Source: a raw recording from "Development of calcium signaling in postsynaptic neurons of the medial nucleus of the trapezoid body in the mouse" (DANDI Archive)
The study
The medial nucleus of the trapezoid body (MNTB) is an auditory brainstem relay of glycinergic neurons, each driven by a giant glutamatergic synapse, the calyx of Held. The authors imaged calcium in slices from mice aged one day to three weeks, spanning hearing onset (about day 12), while giving transmitter receptor agonists or trains of electrical stimuli.

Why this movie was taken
It is one of many recordings in the collection, here with 100 Hz electrical stimulation of a slice from a male mouse at postnatal day 7; the same session includes 10 and 50 Hz files. Stimulation times are not stored. Widefield GCaMP fluorescence brightens as calcium rises. Left: fluorescence, fixed contrast, not corrected for bleaching. Right: smoothed dF/F against each pixel's running 40 s median after removing a linear trend (black -3.9%, dark grey none, white +11.8%), so slow or sustained changes are suppressed. Paired light and dark edges suggest tissue movement; horizontal bands or uniform shifts may be optical. Motion is uncorrected. The clip has 97 frames, about 2 s apart (0 to 191.7 s), from every second raw frame of 31-223 of 240, binned 4x4; brief events may be missed. Scale is not recorded; orientation may be rotated or mirrored.

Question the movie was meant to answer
Does calcium in MNTB cells change around 100 Hz stimulation at this age, and if so where and when?

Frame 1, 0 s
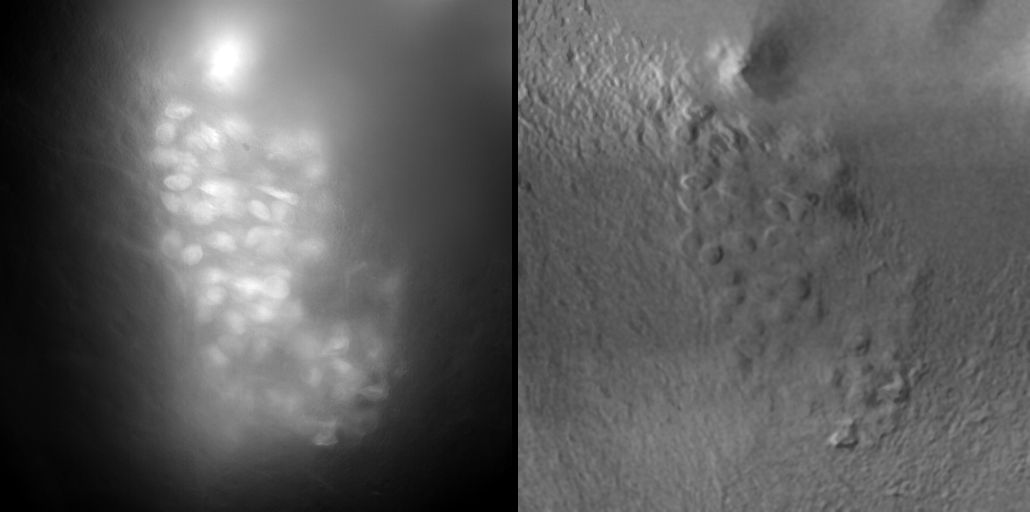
The MNTB principal neurons lie here as a packed column of rounded, GCaMP-filled cell bodies, and at this moment they look quiet, with no convincing calcium rise in any of them. In this nucleus each principal neuron is typically driven by one calyx of Held, a giant glutamatergic terminal gripping the soma, and passes glycinergic inhibition to other auditory nuclei. At postnatal day 7, before hearing onset, the calyx is already large but immature. Work on young calyces shows slower AMPA currents, a strong NMDA component and marked depression during fast trains. A 100 Hz train therefore tests whether repeated release can load the soma with calcium, through NMDA receptors, voltage-gated channels opened by spiking, and perhaps metabotropic release from stores.

The somata are bright in raw fluorescence, but that brightness also reflects GCaMP expression and focus, so it does not establish high resting calcium. In dF/F most carry a light rim opposite a dark one rather than filling evenly, which means the slice is slightly displaced from its typical position. The intense blurred patch beyond one end of the column shows the same pairing and cannot be read as activity; its identity is uncertain. Whether stimulation has begun is unknown.

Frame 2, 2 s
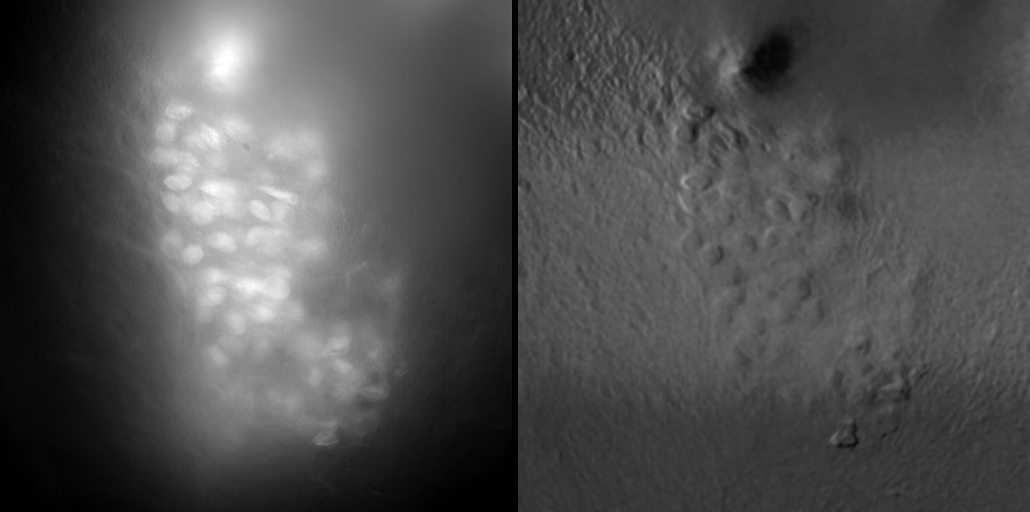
The principal neurons stay quiet over these two seconds: no soma fills evenly with added GCaMP signal, and none stands out from its neighbours. The same cells keep the same light and dark rims, so the slice is still slightly displaced rather than the neurons newly active. The tissue toward and beyond both ends of the column dims together, leaving the middle relatively lighter, and this runs straight through somata and the surrounding cell-poor tissue alike. Calcium entry driven by calyces should instead pick out the cell bodies, so this is most likely a change in illumination or exposure.

If a 100 Hz train had just recruited many of these neurons, calcium summed from closely spaced spikes and NMDA receptor current would probably outlast the train, since GCaMP reports its decay slowly. A large, shared response therefore looks unlikely here, although a small or brief one could fall between the sampled frames.

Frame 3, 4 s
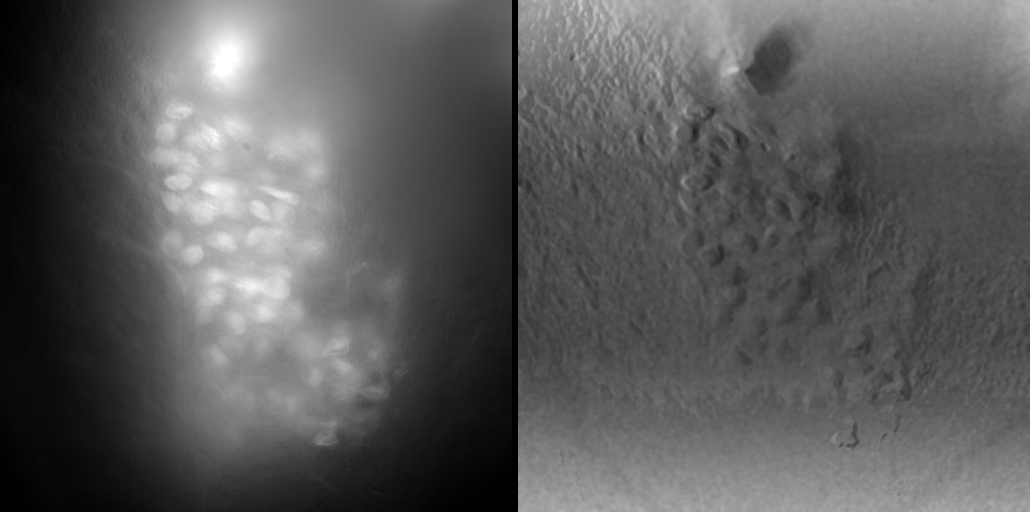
The principal neurons still show no calcium rise; if anything, several somata in the middle and far parts of the column read slightly darker in dF/F than the tissue between them. That is the opposite of what calyx-driven calcium entry would produce, and because the dark areas hug the same side of each cell, small tissue displacement explains them better than a fall in calcium.

Beyond both ends of the column, the tissue has swung within two seconds from about its baseline to roughly 5% above it, while the column's middle has darkened slightly. The two ends change together and across sparsely labelled tissue where few GCaMP-filled somata lie, so the swing does not follow the neurons or their inputs. Fluctuating illumination or camera exposure is the likely source. A real response will have to show against this background, either as somata filling relative to their immediate surroundings or as a rise in the column's middle, which these bands largely spare.

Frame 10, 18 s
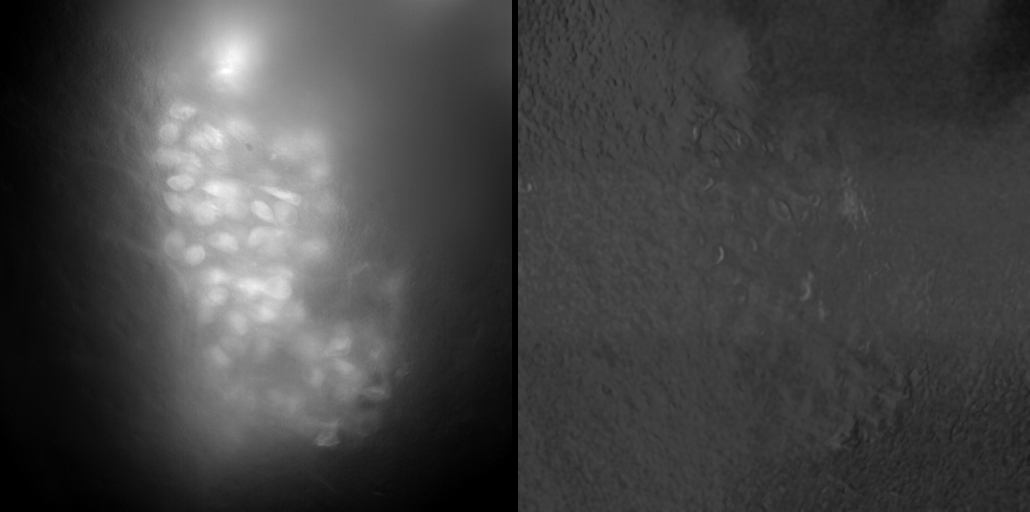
The principal neurons go on showing no calcium rise that can be separated from movement, while the slice settles toward its typical position. Somata across the column shift together by a small fraction of a cell width, and their paired light and dark rims fade, most clearly between 12 and 16 s. The dark zone beside the intense patch disappears over the same period, which supports displacement there too rather than a change in activity.

By 16 s a few somata in the middle of the column carry thin bright crescents, still present at 18 s. A calyx also cups its soma, so the shape is tempting, but calcium entering a neuron would be expected to spread through its cytoplasm, and these cell bodies do not fill. Residual movement or a focus change at a sharp cell edge is more likely. The broad bands keep reversing across cells and cell-poor tissue alike, again favouring an optical origin. No response to 100 Hz stimulation is evident yet, though brief or sustained calcium changes could be missed.

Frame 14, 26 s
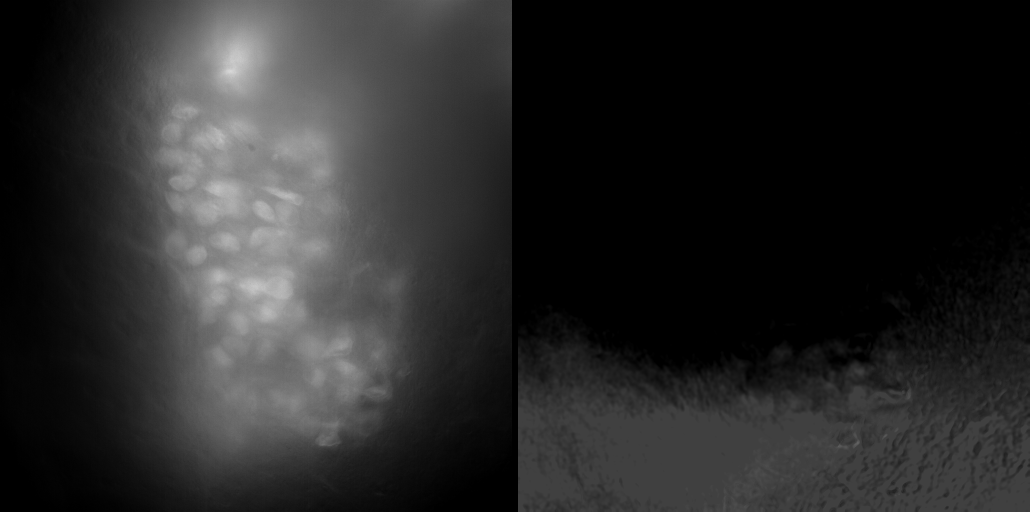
The principal neurons drift gradually past their typical position from 18 to 24 s, and their calcium still shows no clear, separable rise. Crescents strengthen and spread to more somata, mostly on the same side of each cell, which fits displacement of the slice. By 24 s a few somata and the haze around them also look slightly lighter along one flank of the column. A weak calcium rise is possible there, but a focus change is at least as likely, because cell bodies and surrounding tissue lighten together.

At 26 s, fluorescence drops abruptly in most of the column, the intense patch and the cell-poor tissue alike, sparing the far end. Neurons could not lower calcium in unlabelled surroundings, so excitation light or exposure probably fell during part of the frame. The somata keep their shapes in raw fluorescence, arguing against sudden tissue damage. The drop pushes dF/F below its displayed range, so a modest response could be hidden, and it cannot be used to time the stimulus.

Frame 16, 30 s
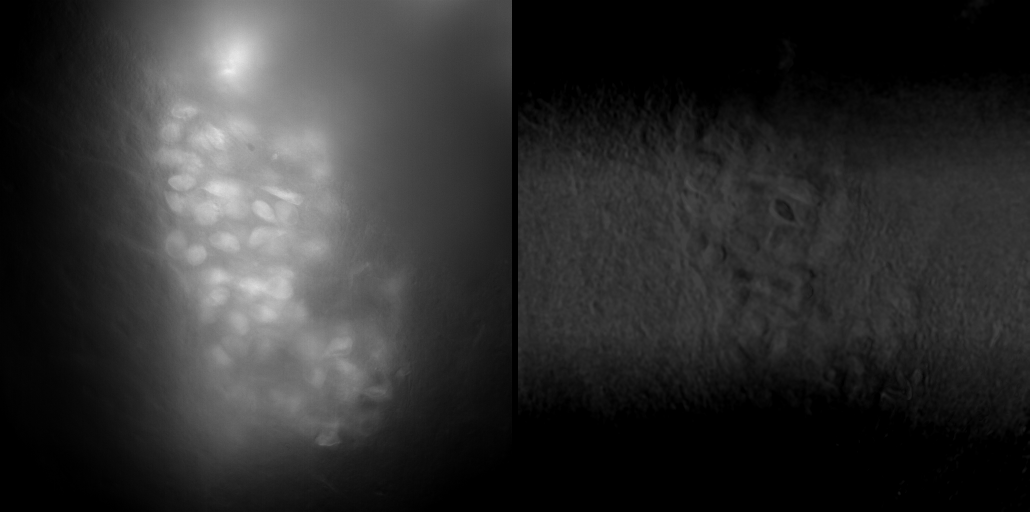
The principal neurons come through the light loss without a visible calcium rise. At 28 s nearly all the somata, along with the unlabelled tissue, fall below the displayed dF/F range, including the far end spared at 26 s. The loss therefore lasted or recurred beyond the single frame I suggested. By 30 s only the middle of the column is readable again, still slightly below baseline, while both ends stay hidden.

In that readable part, a spindle-shaped soma is darker than its surroundings inside a lighter rim, and several neighbours show weaker dark centres or edges. Synaptically driven calcium entry would brighten the cytoplasm instead. A rim on all sides fits a small focus change better than sideways displacement. Calcium falling in that one cell, or a baseline raised by brighter signal at other times, is possible but unproven. The somata keep their outlines, so there is no sign of swelling or damage. A response during the hidden frames cannot be excluded.

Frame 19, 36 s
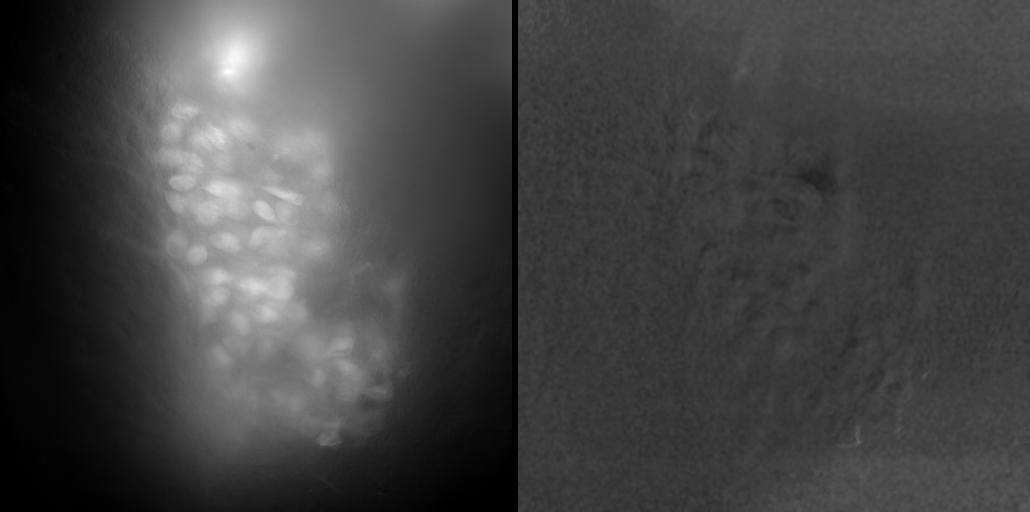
The principal neurons become readable along the whole column again by 36 s, and none has filled with extra calcium signal. Both ends stay hidden through 34 s, then recover together with the unlabelled tissue, so this is light returning and not a synaptic response. The return is incomplete: raw fluorescence in the middle of the column settles about 7% below its level at 24 s, and tissue with few cells also ends lower, so a lasting loss of excitation light or focus explains it better than calcium falling in the neurons. Cells at the far end show only thin bright edges, as expected from slight displacement or defocus. A large calcium rise outlasting the light loss is therefore unlikely, though a brief one could have ended unseen.

The spindle-shaped soma's dark centre and light rim fade together from 30 to 36 s, which supports a settling focus, although calcium recovering in that cell is not excluded. From 32 s, a small diffuse patch at the column's flank, beside an elongated soma, turns dark and stays dark. Its persistence and local extent set it apart from the bands. It could be an out-of-focus neuron whose calcium has fallen, or a focus shift; the lighter arc beside it favours the latter.

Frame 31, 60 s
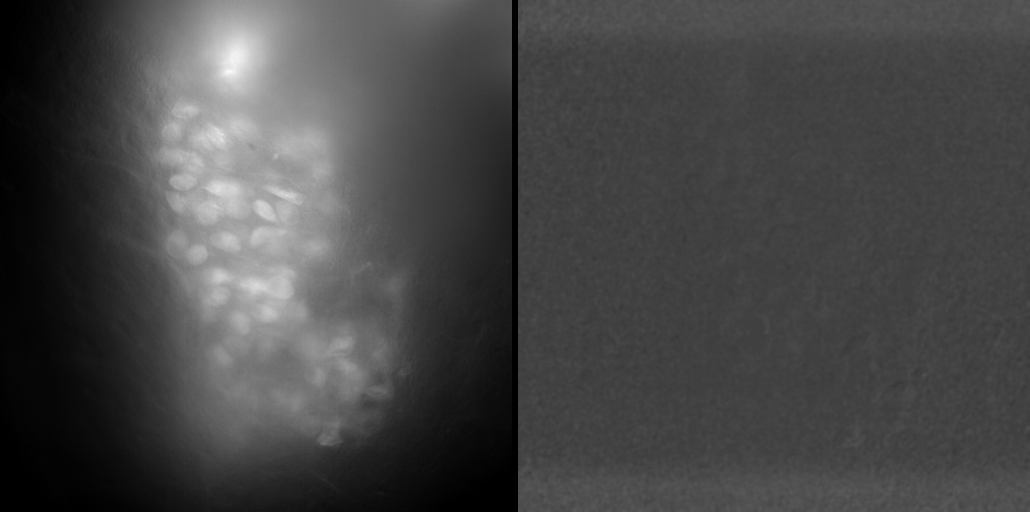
The principal neurons settle into their steadiest stretch so far, with no calcium rise recruiting the column. Displacement edges still outline many somata at 40 and 44 s, fade sharply by 48 s, and are almost gone from 52 to 60 s. The dark patch at the flank fades over the same period, which favours a focus shift over a neuron losing and then regaining calcium.

One soma at the far tip deserves caution: at 48 s it looks faintly lighter across part of its body, not only at an edge. It is flat by 52 s and barely lighter at 60 s, so weak calcium entry is possible, but residual movement of this sharp-edged cell is likelier.

At 56 s both ends lose light again while the middle somata stay flat. Flat dF/F could hide a sustained calcium level, but raw soma brightness also looks unchanged since 36 s, arguing against a large plateau. Brief responses could still be missed.

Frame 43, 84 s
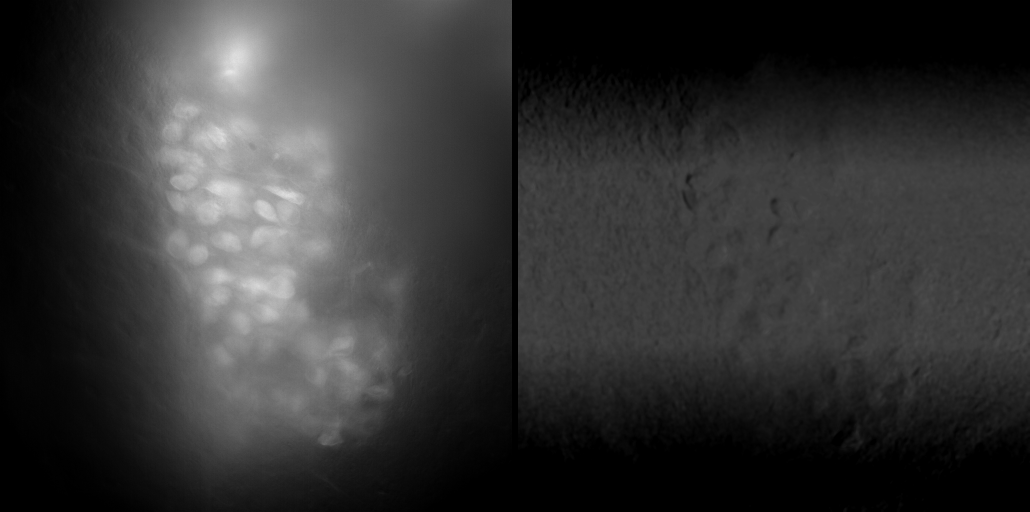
The principal neurons still show no calcium rise that fills their cell bodies; the slice shifts under them one way and then the other. From 68 to 76 s, light crescents strengthen on many somata, including one edge of the spindle-shaped cell, with dark patches beside some of them. By 80 s these have nearly vanished, and at 84 s dark crescents mark that same edge and several neighbours. Calcium entering through NMDA receptors or voltage-gated channels would not alternately lighten and darken the same narrow cell margin while leaving the cytoplasm flat, so movement through the typical position is the better reading.

The soma at the far tip carries a light side against a dark one at 72 and 76 s, which strengthens the movement explanation for its faint lightening at 48 s. Light falls at both ends at 64 s and more deeply at 84 s, across cells and cell-poor tissue alike, so a response there could be hidden. The middle somata stay readable and give no sign of shared recruitment.

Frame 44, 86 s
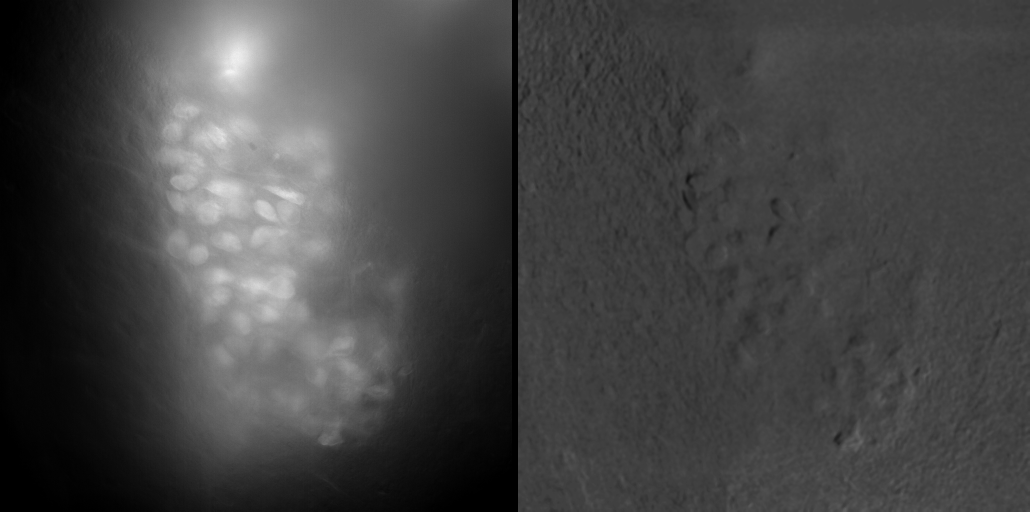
The principal neurons at both ends become readable again within these two seconds, and none has filled with extra calcium signal. The light returns across somata and cell-poor tissue together, so this is not a synaptic response. Summed GCaMP signal after a 100 Hz train would probably decay over more than one sampled interval, so a large rise hidden at 84 s now looks unlikely, although a small or brief one does not.

The dark crescents seen at 84 s persist on the same margins and sharpen slightly, so the slice is still displaced in that direction. At the far tip, a soma is lighter over part of its body beside a sharp dark edge, and a few neighbours carry faint light patches. Weak local calcium entry is possible there, but the tip soma's pairing was already discernible at 84 s through the dimming, which favours continued displacement over new activity.

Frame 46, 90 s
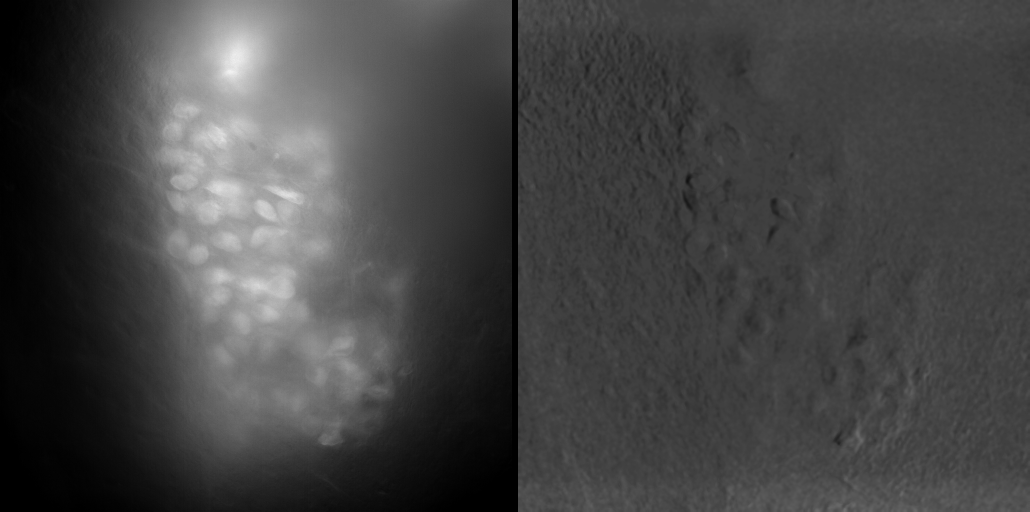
The principal neurons stay without a visible calcium rise from 86 to 90 s, and the slice holds its displaced position. The dark crescents keep to the same margins of the spindle-shaped soma and the cells along the column's flank at 86, 88 and 90 s, while the cytoplasm inside them does not brighten. The light patch on the far-tip soma also stays paired with its dark edge and does not spread through the cell, so it still gives no good evidence of local calcium entry.

Several somata in the lower middle of the column, and one spot nearer the far end, look slightly darker by 90 s. Recovery from an earlier calcium rise could darken a cell, but no such rise was seen here, so a small focus change or further displacement is likelier. The tissue beyond the far end lightens slightly without following any cell bodies, again suggesting an optical cause. Nothing here marks a 100 Hz train.

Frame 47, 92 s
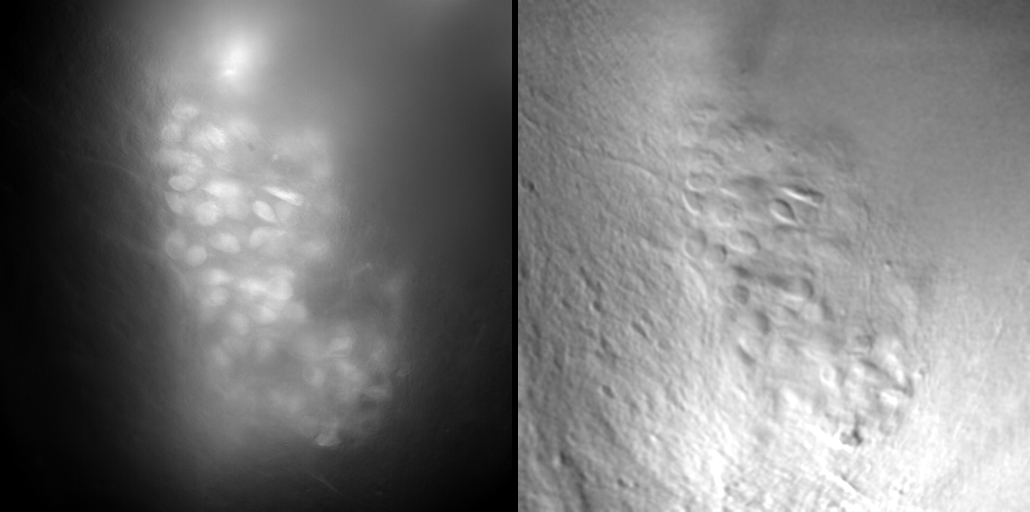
The principal neurons and the tissue around them brighten abruptly between 90 and 92 s, probably as a 100 Hz train drives calcium into many labelled cells and processes at once. Fluorescence rises by roughly 9% across the middle of the column, where the light bands have so far had little effect, and more beyond the far end. Other recordings of postnatal day 7 slices in this collection, including one of this same field, begin a similar rise at about the same time, so a fixed stimulus time explains it better than chance light changes or spontaneous firing.

The tissue also jolts, by a little under a tenth of a soma width, toward the far end and one flank. Many somata, including the spindle-shaped cell, therefore carry light margins on that side and dark margins opposite, and several mid-column somata look darker than their surroundings. Once this displacement is allowed for, a few somata in the middle and toward the far end already exceed their surroundings slightly, so some cell bodies have probably started to fill.

The glow also covers cell-poor tissue. Scattered light from labelled cells and processes at other depths could veil the field in that way, but added light may contribute, especially at the ends.

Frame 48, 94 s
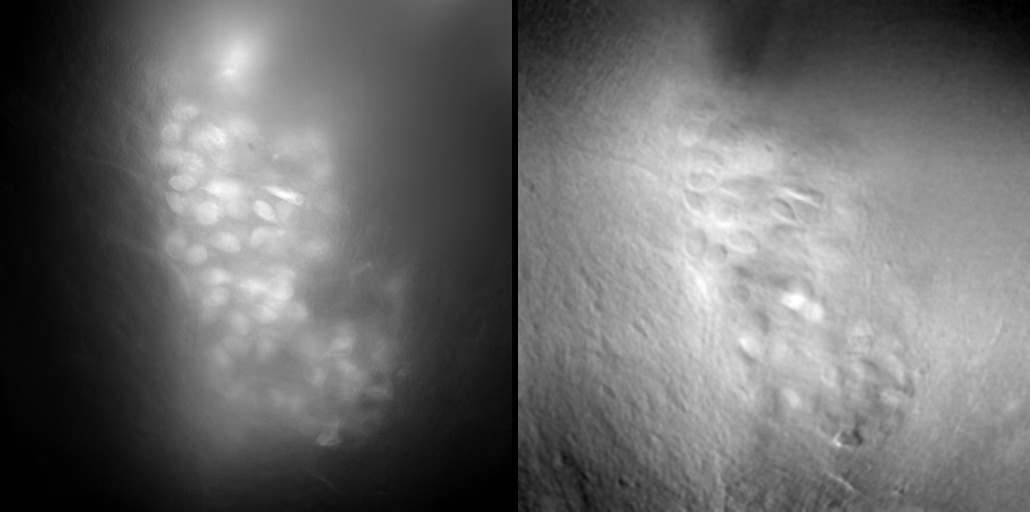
The calcium response reaches its peak, and individual principal neurons now stand out within it. Between 92 and 94 s, two adjoining mid-column somata fill across their bodies, and raw fluorescence also brightens there. A flank soma and one nearer the far end fill more weakly, the flank cell still with a displacement edge. Neighbouring cells keep the same rims, only fainter, so movement alone does not explain selective filling, although a local focus change could add to it.

The rest of the middle column keeps rising too, from about 9% to 12%, even though both ends lose light together. That end-to-end loss is the familiar optical banding laid over the response; it does not cancel the rise. The diffuse part probably comes from active cells and processes at other depths, blurred by widefield imaging, so a soma that does not stand out is not necessarily silent.

Calcium probably enters through voltage-gated channels during spiking and through NMDA receptors. The onset shared with other recordings points to the electrical train. The somata that fill most may have intact, stimulated calyceal axons, since slicing cuts many of them, but they may also just lie nearest to focus.

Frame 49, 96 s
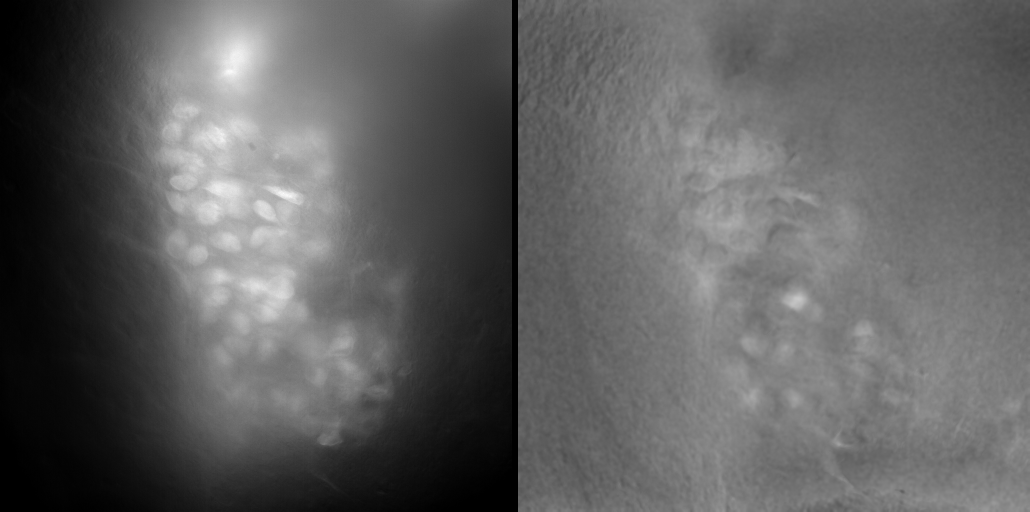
The calcium response is now fading, at different rates in different principal neurons. The diffuse rise across the middle column halves between 94 and 96 s as the slice settles, and most displacement rims vanish. The brightest mid-column soma stays filled, while its adjoining neighbour falls almost to its surroundings. The flank soma and the one nearer the far end persist without their strong edges. A soma on the opposite flank and another near the far end now stand out more from their surroundings, because their signal falls more slowly than the diffuse glow; they do not clearly rise later.

This persistence without rims strengthens the case for calcium, which would decay as pumps and exchangers clear it and GCaMP releases it. The neighbour's faster fall could reflect fewer spikes, a smaller load or faster clearance, though a focus change may contribute.

Diffuse lightening is strongest over the upper column and one flank, which favours out-of-focus labelled cells or processes, and weaker in cell-poor tissue, where it is also falling. A train that began around 90-92 s is the most likely cause.

